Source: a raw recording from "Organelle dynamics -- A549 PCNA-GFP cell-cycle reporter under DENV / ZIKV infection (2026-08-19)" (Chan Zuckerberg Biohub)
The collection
Live A549 human lung adenocarcinoma cells, endogenously tagged with PCNA-GFP, were left uninfected (well B2) or infected at MOI 5 with Dengue (B3) or Zika virus (B4), 25 fields per condition, to record organelle and cell-cycle dynamics. 70,000 cells were seeded per well. Imaging was in 3D on the mantis label-free and light-sheet microscope.

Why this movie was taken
It is one Zika-well field among many, not chosen for what it shows, and it may be uneventful. Left panel: fluorescence, white = PCNA, a reporter of S-phase DNA replication foci. Right panel: label-free phase of the same field, one plane. No channel reports which cells are infected. 67 frames, 30 min apart, from 5 h to 38 h after infection; the virus was added before filming. 0.227 µm per pixel. Fluorescence is a projection that may not span the cells' whole depth, shown with gamma 0.55 and fixed contrast; the brightest parts can saturate. Bleaching, drift and focus are not corrected. Fields of one well can overlap, so they are not independent replicates.

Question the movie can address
Over this period in the Zika-exposed well, what happens, if anything, to the PCNA signal and its pattern in nuclei, to cell division, and to cell number and shape?

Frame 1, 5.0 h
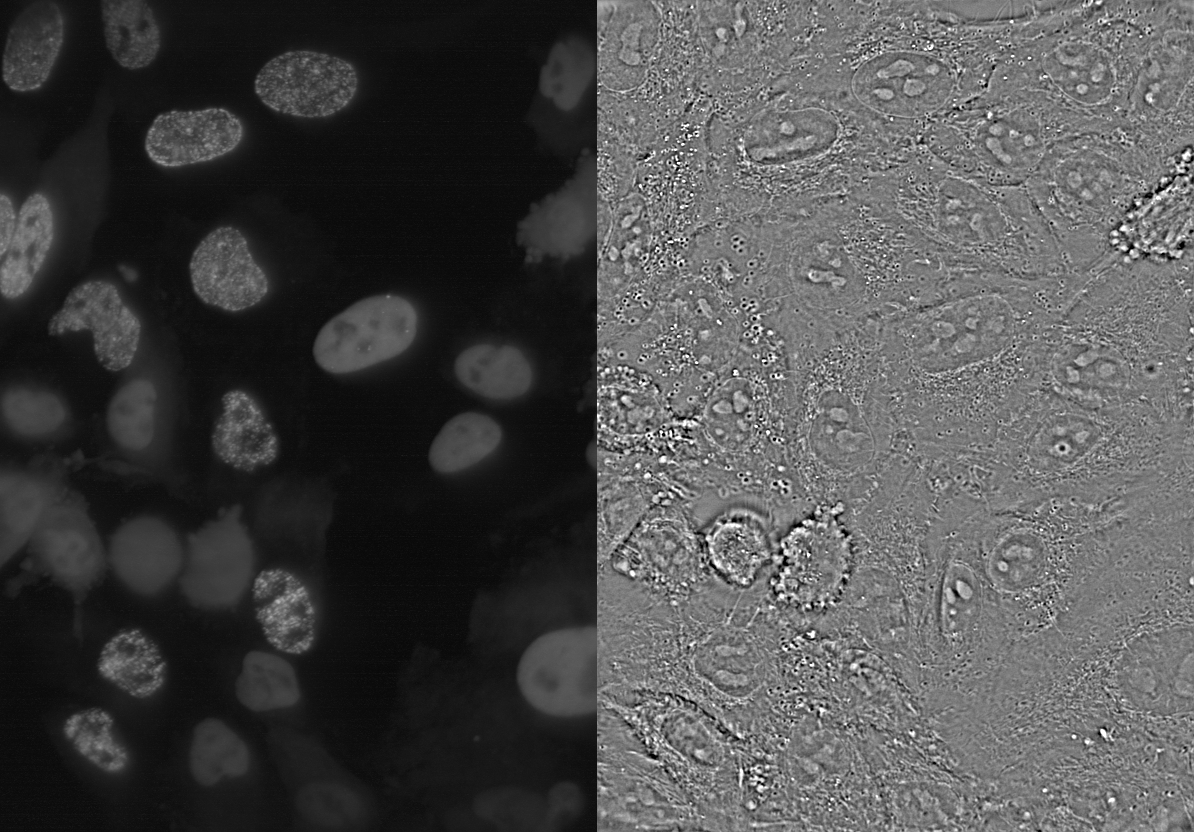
These A549 lung carcinoma cells carry GFP on their own PCNA, the sliding clamp that holds DNA polymerase on its template. In G1 and G2, PCNA is spread through the nucleoplasm. In S phase it gathers at replication sites, whose arrangement shifts from many fine foci to sites at the nuclear rim and around nucleoli, then to a few large late ones. At mitosis the nuclear envelope breaks down and PCNA fills the rounded cell. Zika is an RNA virus that copies itself on ER membranes in the cytoplasm, so any effect on this cycle would be indirect, through stress, checkpoint or death signalling. At MOI 5 most cells probably met virus, but nothing here shows which are infected.

At 5 h the population is cycling out of step. About a dozen nuclei are packed with PCNA foci and are replicating DNA; one upper nucleus has foci lining its rim, suggesting mid S phase. Others are smooth, with dark holes where nucleoli exclude PCNA, fitting G1 or G2. One large smooth nucleus keeps a few tiny dots, perhaps finishing S phase. Most cells are flat and spread with prominent nucleoli. Two neighbouring rounded cells show PCNA throughout the cell body: they may be mitotic, but their rough, blebbed edges in phase also fit detachment or early death.

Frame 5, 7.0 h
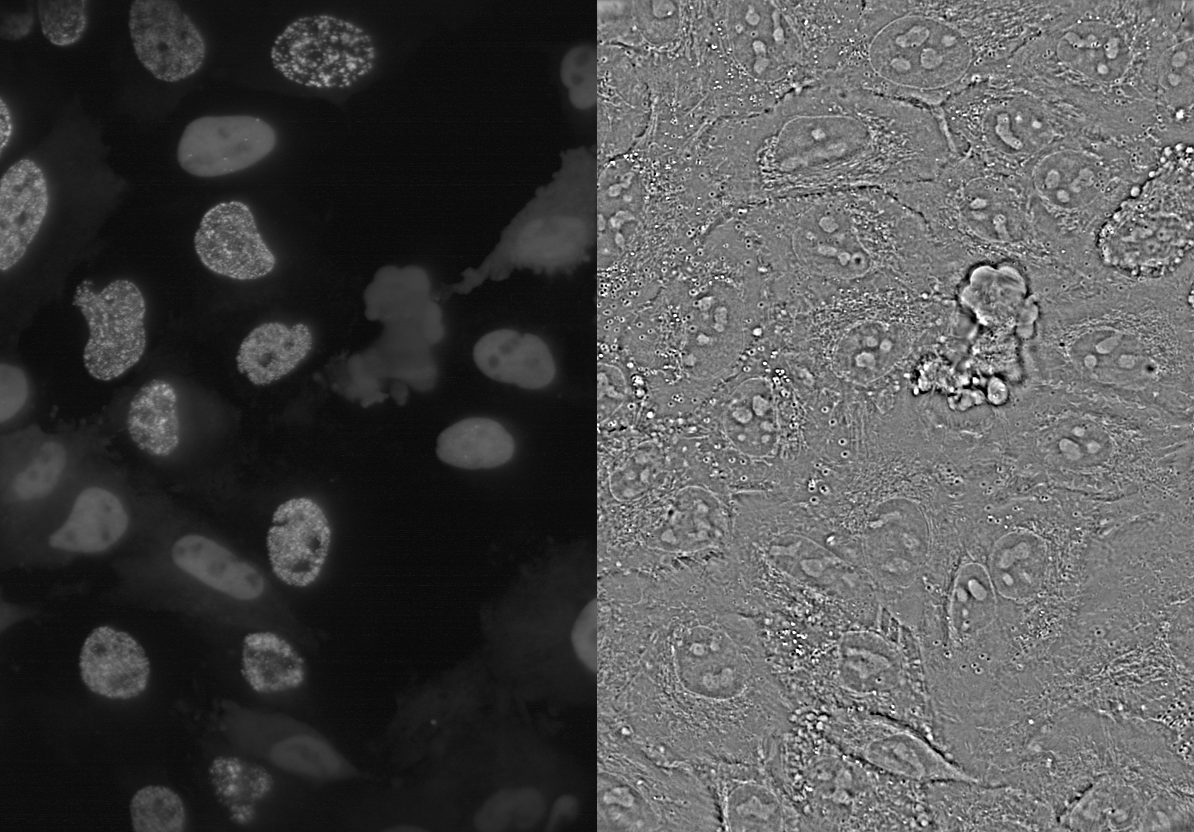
The cell cycle is running at every stage. The cell with the foci-lined nucleus finishes replicating: its PCNA gathers into coarser patches by 6.0 h, a few large late-S spots by 6.5 h, then disperses into a smooth G2-like nucleus by 7.0 h as clamps come off finished DNA. Two dim, smooth nuclei gain foci from about 6.5 h, so those cells are probably entering S phase from G1.

The large smooth nucleus with tiny dots proves to have been in G2. By 6.5 h its envelope has broken down, PCNA fills the rounding cell, and retraction fibres hold it to the substrate. By 7.0 h it is a blebbing, two-part mass, probably in cytokinesis, though a failed or dying mitosis is not excluded.

The earlier suspicion of death in the rounded pair was wrong: they rebuilt nuclei by 5.5 h and flattened, as new daughters do. Nothing here suggests that virus exposure has blocked replication or mitotic exit.

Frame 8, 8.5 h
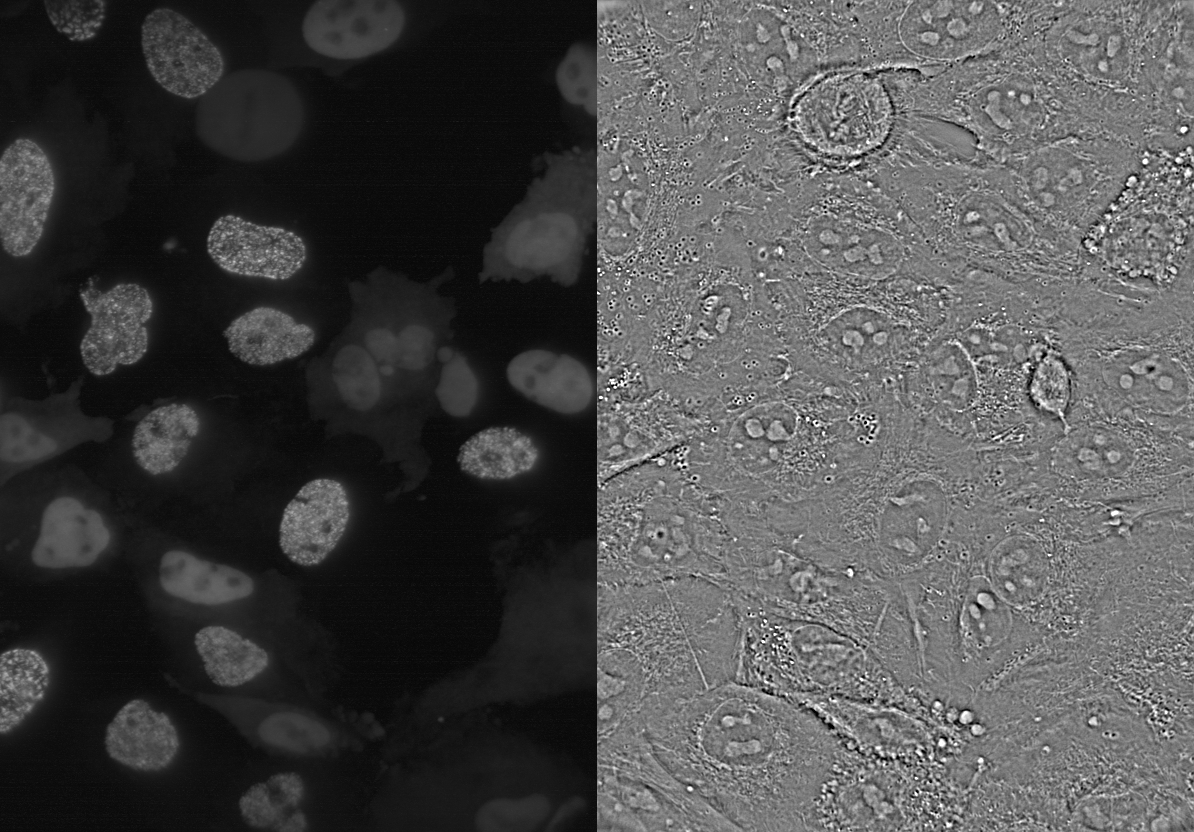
Replication and mitotic entry continue, but one division has probably gone wrong. The blebbing two-part cell spreads back onto the substrate and reforms nuclei by 8.5 h: one broad PCNA-filled cytoplasm seems to hold an oval nucleus and at least two rounded lobes, beside a small, compact cell body evenly filled with PCNA, in which no separate nucleus is clear. Chromosomes were probably missegregated and cytokinesis was unequal or incomplete, though overlapping daughters could look similar. A549 cells are aneuploid and make such errors without infection, so this need not be viral.

The upper smooth, G2-like nucleus stays intact through 8.0 h; by 8.5 h its envelope is gone and the cell has rounded up, with PCNA throughout except a narrow band where aligned chromosomes exclude it, consistent with metaphase. Near the top edge, a nucleus with coarse late-S foci becomes smooth by 8.0 h, finishing S phase. A smooth nucleus below the abnormal division abruptly gains foci by 7.5 h and keeps them, so it has probably entered S phase.

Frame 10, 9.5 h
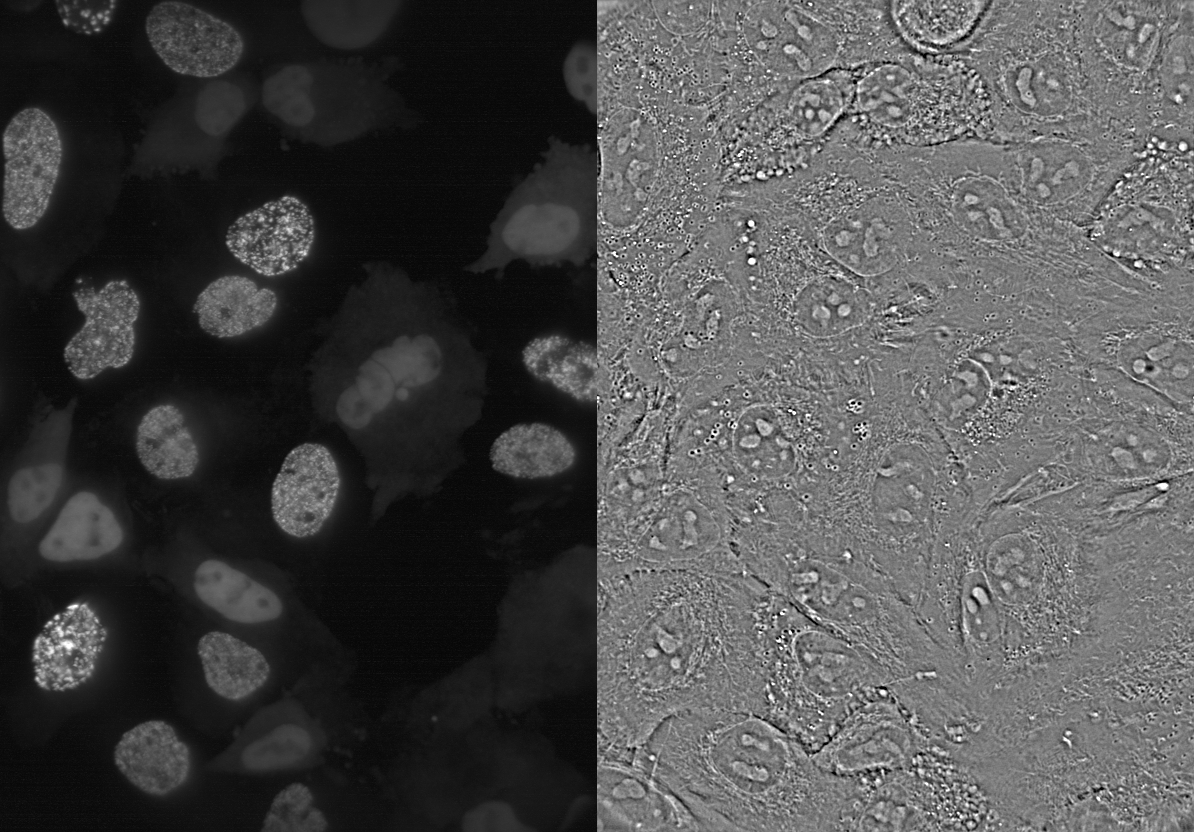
The division machinery still works: the upper metaphase cell splits by 9.0 h into two daughters that rebuild nuclei and begin to flatten by 9.5 h, so it went from aligned chromosomes to new nuclei within an hour. The smooth nucleus at the top edge, probably the one that recently finished S phase, loses its envelope by 9.5 h, leaving PCNA throughout a rounded cell that is entering mitosis.

The abnormal division now looks like failed cytokinesis. The small compact body is no longer separate by 9.0 h, and one flat cytoplasm holds a cluster of nuclear lobes plus a tiny micronucleus-like body. The small body probably fused back through a persisting bridge, although overlap remains possible.

Replication advances too. The lower-left nucleus gathers PCNA into bright clumps, suggesting mid-to-late S, and the rim-lined upper nucleus coarsens. A smooth nucleus at the right gains foci by 9.0 h, probably entering S phase. No cell visibly dies.

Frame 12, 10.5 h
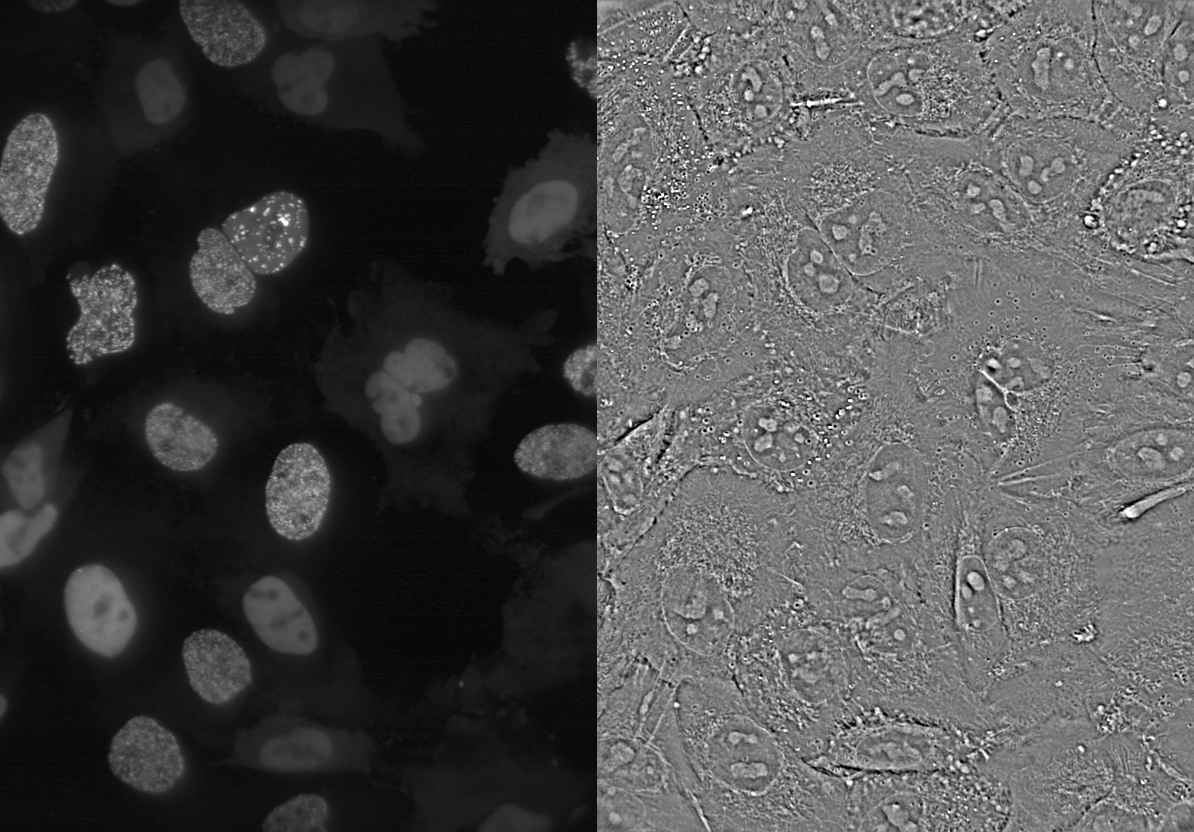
Two cells reach the end of DNA replication, and one shows how abruptly it stops. In the lower-left nucleus PCNA condenses into large late-S clumps at 10.0 h, then is smooth by 10.5 h except for a few tiny dots: clamps have been unloaded from finished DNA, and the cell has entered G2. The once rim-lined upper nucleus is slightly behind, with a few bright spots over a diffuse pool. The indented nucleus at the left sharpens its foci along its edge, suggesting progress into mid S.

The rounded cell at the top edge has flattened by 10.5 h, with dim PCNA again concentrated in nuclei, so it has left mitosis, although the edge hides whether it divided cleanly. The earlier upper daughters move apart, and a thin strand between them is probably a persisting intercellular bridge.

The failed-cytokinesis cell remains a single spread cytoplasm with clustered smooth lobes and a micronucleus-like body, which supports multinucleation. No cell visibly dies.

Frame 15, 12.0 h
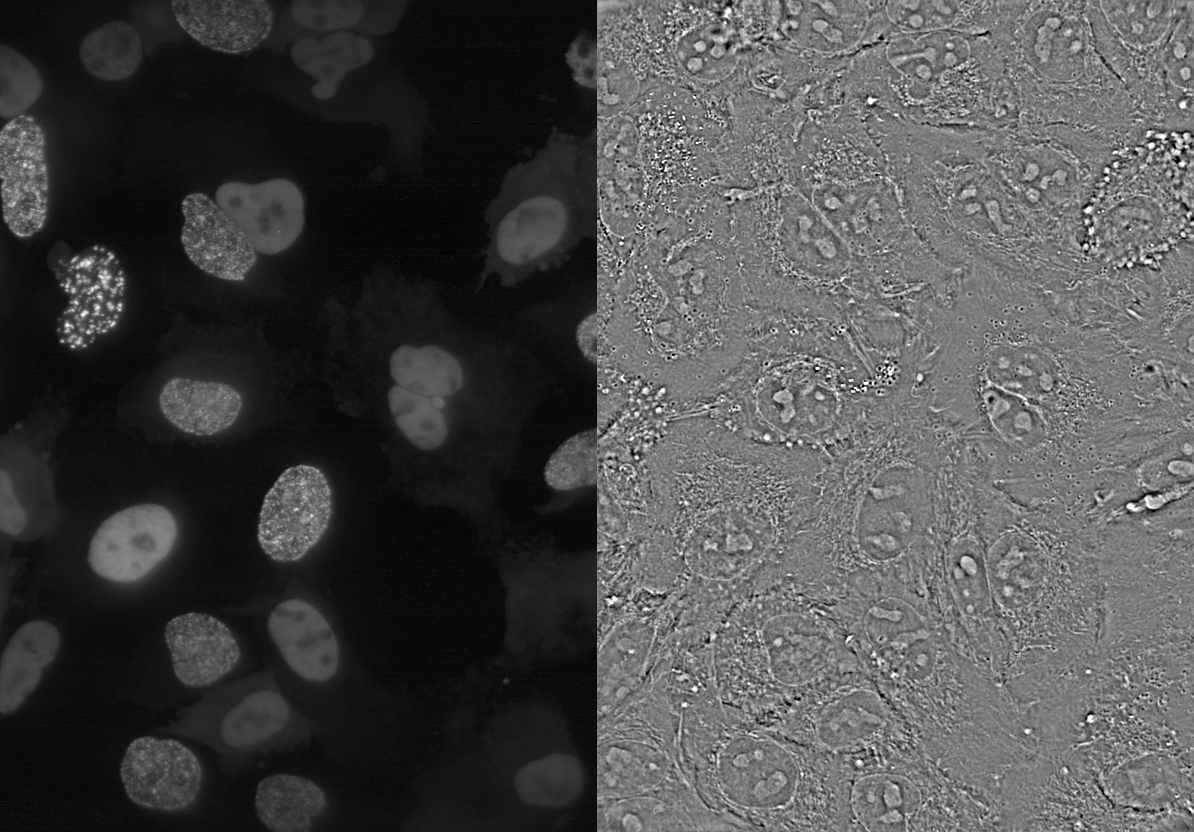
Replication finishes in one cell and advances in others, so the S-phase programme is still running 12 h after exposure. The upper nucleus with a few late spots turns smooth by 11.0 h and stays so, as clamps leave finished DNA and the cell enters G2. The indented nucleus at the left passes from many fine foci to large, bright clumps by 12.0 h, consistent with late-replicating heterochromatin. In the central oval nucleus, foci sharpen and begin to line the rim, suggesting progress towards mid S.

The lower-left cell remains smooth and has lost its last dots, which supports G2, but has not entered mitosis. The failed-cytokinesis cell has drawn its lobes closer together and shows no foci, so it has not begun replication, whether from a G1 delay or simply too little time.

At the top edge a cell with dim PCNA rounds at 11.5 h and is blebbing at 12.0 h, probably dividing, although the edge hides the outcome. The cell at the upper right has a margin crowded with refractile granules, possibly from retraction or stress, but its nucleus is intact. Meanwhile the narrow lower cell flattens, so cells are not generally retracting.

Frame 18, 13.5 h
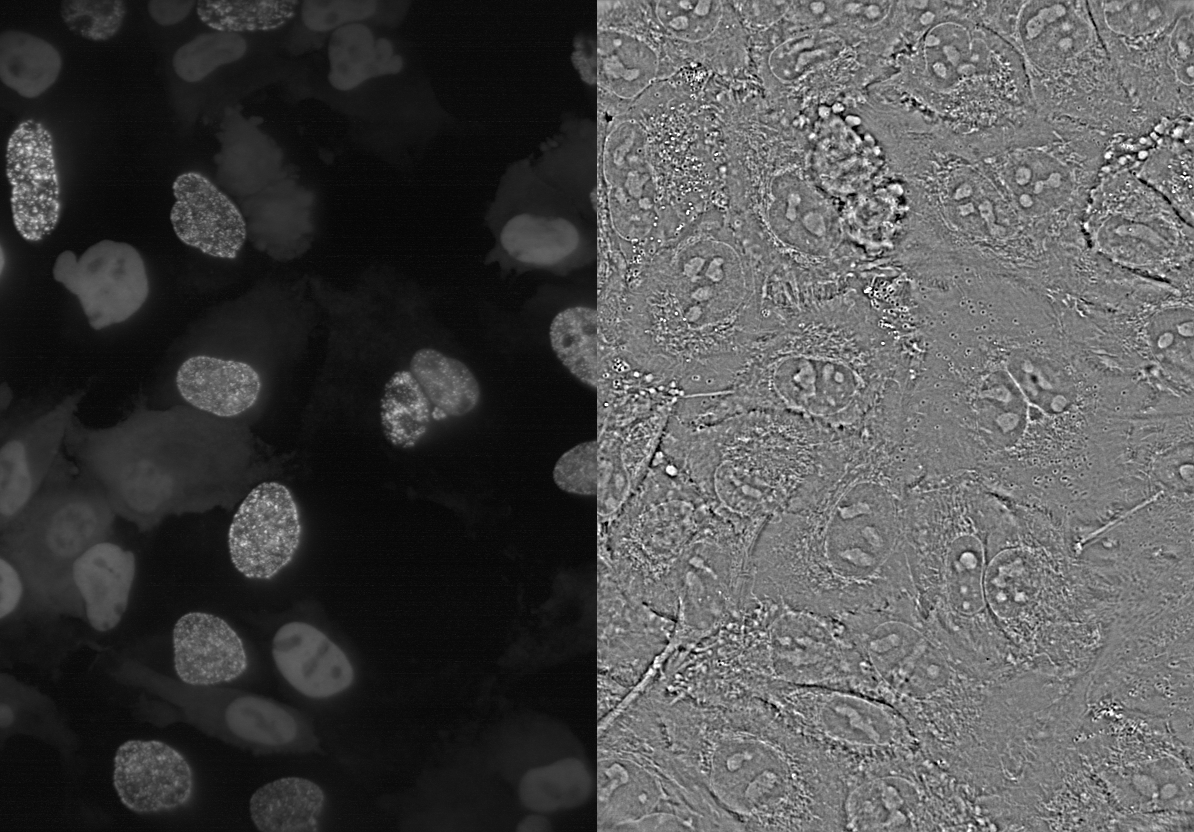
Two cells complete G2 and divide, so mitotic entry and exit still work more than 13 h after exposure. The lower-left cell has lost its envelope by 12.5 h, with PCNA throughout and a faint dark band that fits aligned chromosomes. It is splitting by 13.0 h, and two flattening daughters are concentrating PCNA into dim nuclei by 13.5 h. The upper G2 cell is rounded at 13.0 h and a two-part blebbing mass at 13.5 h, probably in cytokinesis. Both entered mitosis roughly 2 h after losing their replication foci, which argues against a G2 block in these cells.

The indented left nucleus drops its bright late-S clumps by 12.5 h and its last dots by 13.5 h, entering G2. Near the top edge, a daughter of the 9.0 h division gains foci by 12.5 h, so it has probably passed through G1 in only about 3.5 h.

The multinucleate failed-cytokinesis cell gains foci at 13.5 h, coarser and brighter in one lobe. It has probably entered S phase, so tetraploidy imposed no lasting G1 arrest, although the uneven clumps could also reflect repair of missegregated DNA.

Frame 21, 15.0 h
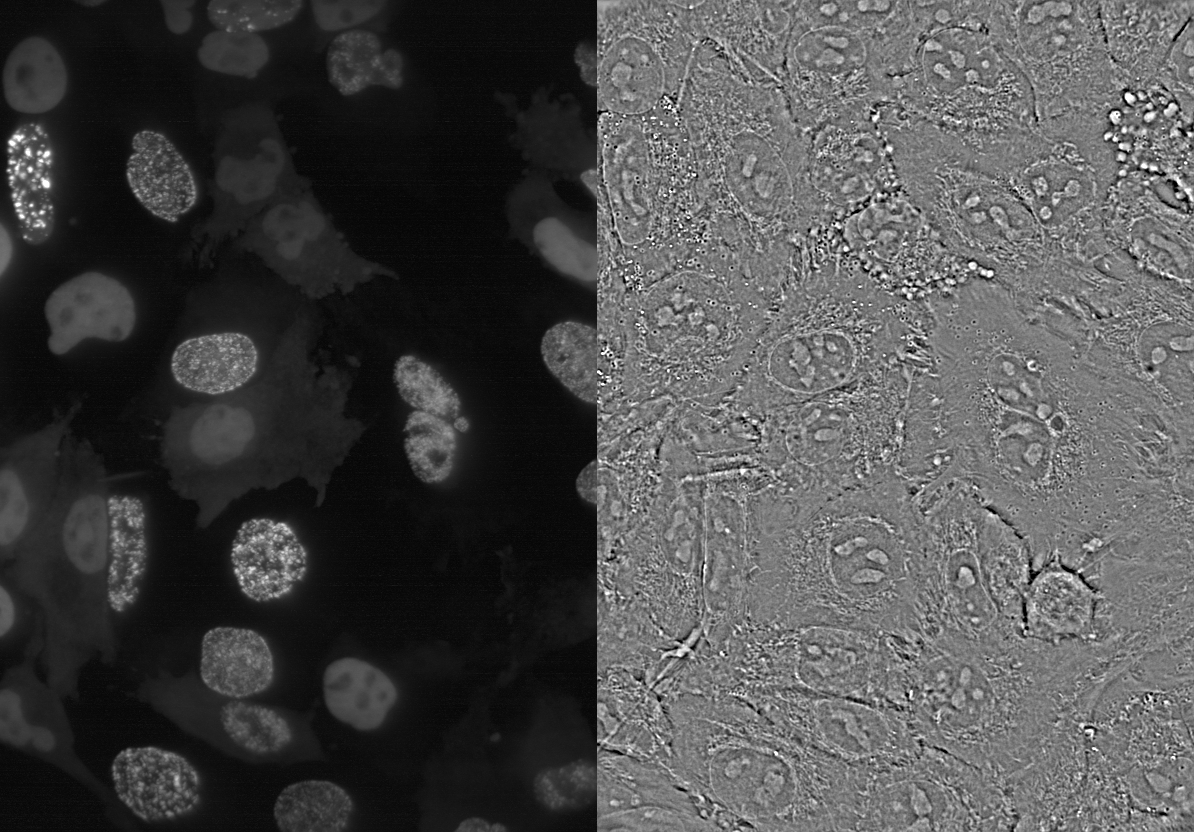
Several cells start replicating their DNA, so S-phase entry continues 15 h after exposure. The smooth lower-left nucleus abruptly fills with PCNA foci at 14.5 h, as does the narrow lower cell's nucleus. By 15.0 h, the lobed nucleus near the top and a lower-right one have foci too. In the multinucleate cell, both main lobes show dense foci from 14.0 h and the micronucleus-like body is bright. This makes S phase more likely than local repair, with shared cytoplasm probably driving the nuclei nearly together. The elongated left-edge nucleus coarsens into large late-S clumps.

The upper dividing cell completes its split: two flattening daughters have regained nuclei by 15.0 h. Another cell rounds and aligns chromosomes by 14.5 h, visible only in phase, and has left that state by 15.0 h, though only one rounded product is clear. It lacks detectable PCNA, so the reporter misses some cells.

The upper-right cell's margin blebs more, from retraction or stress, but no death is established.

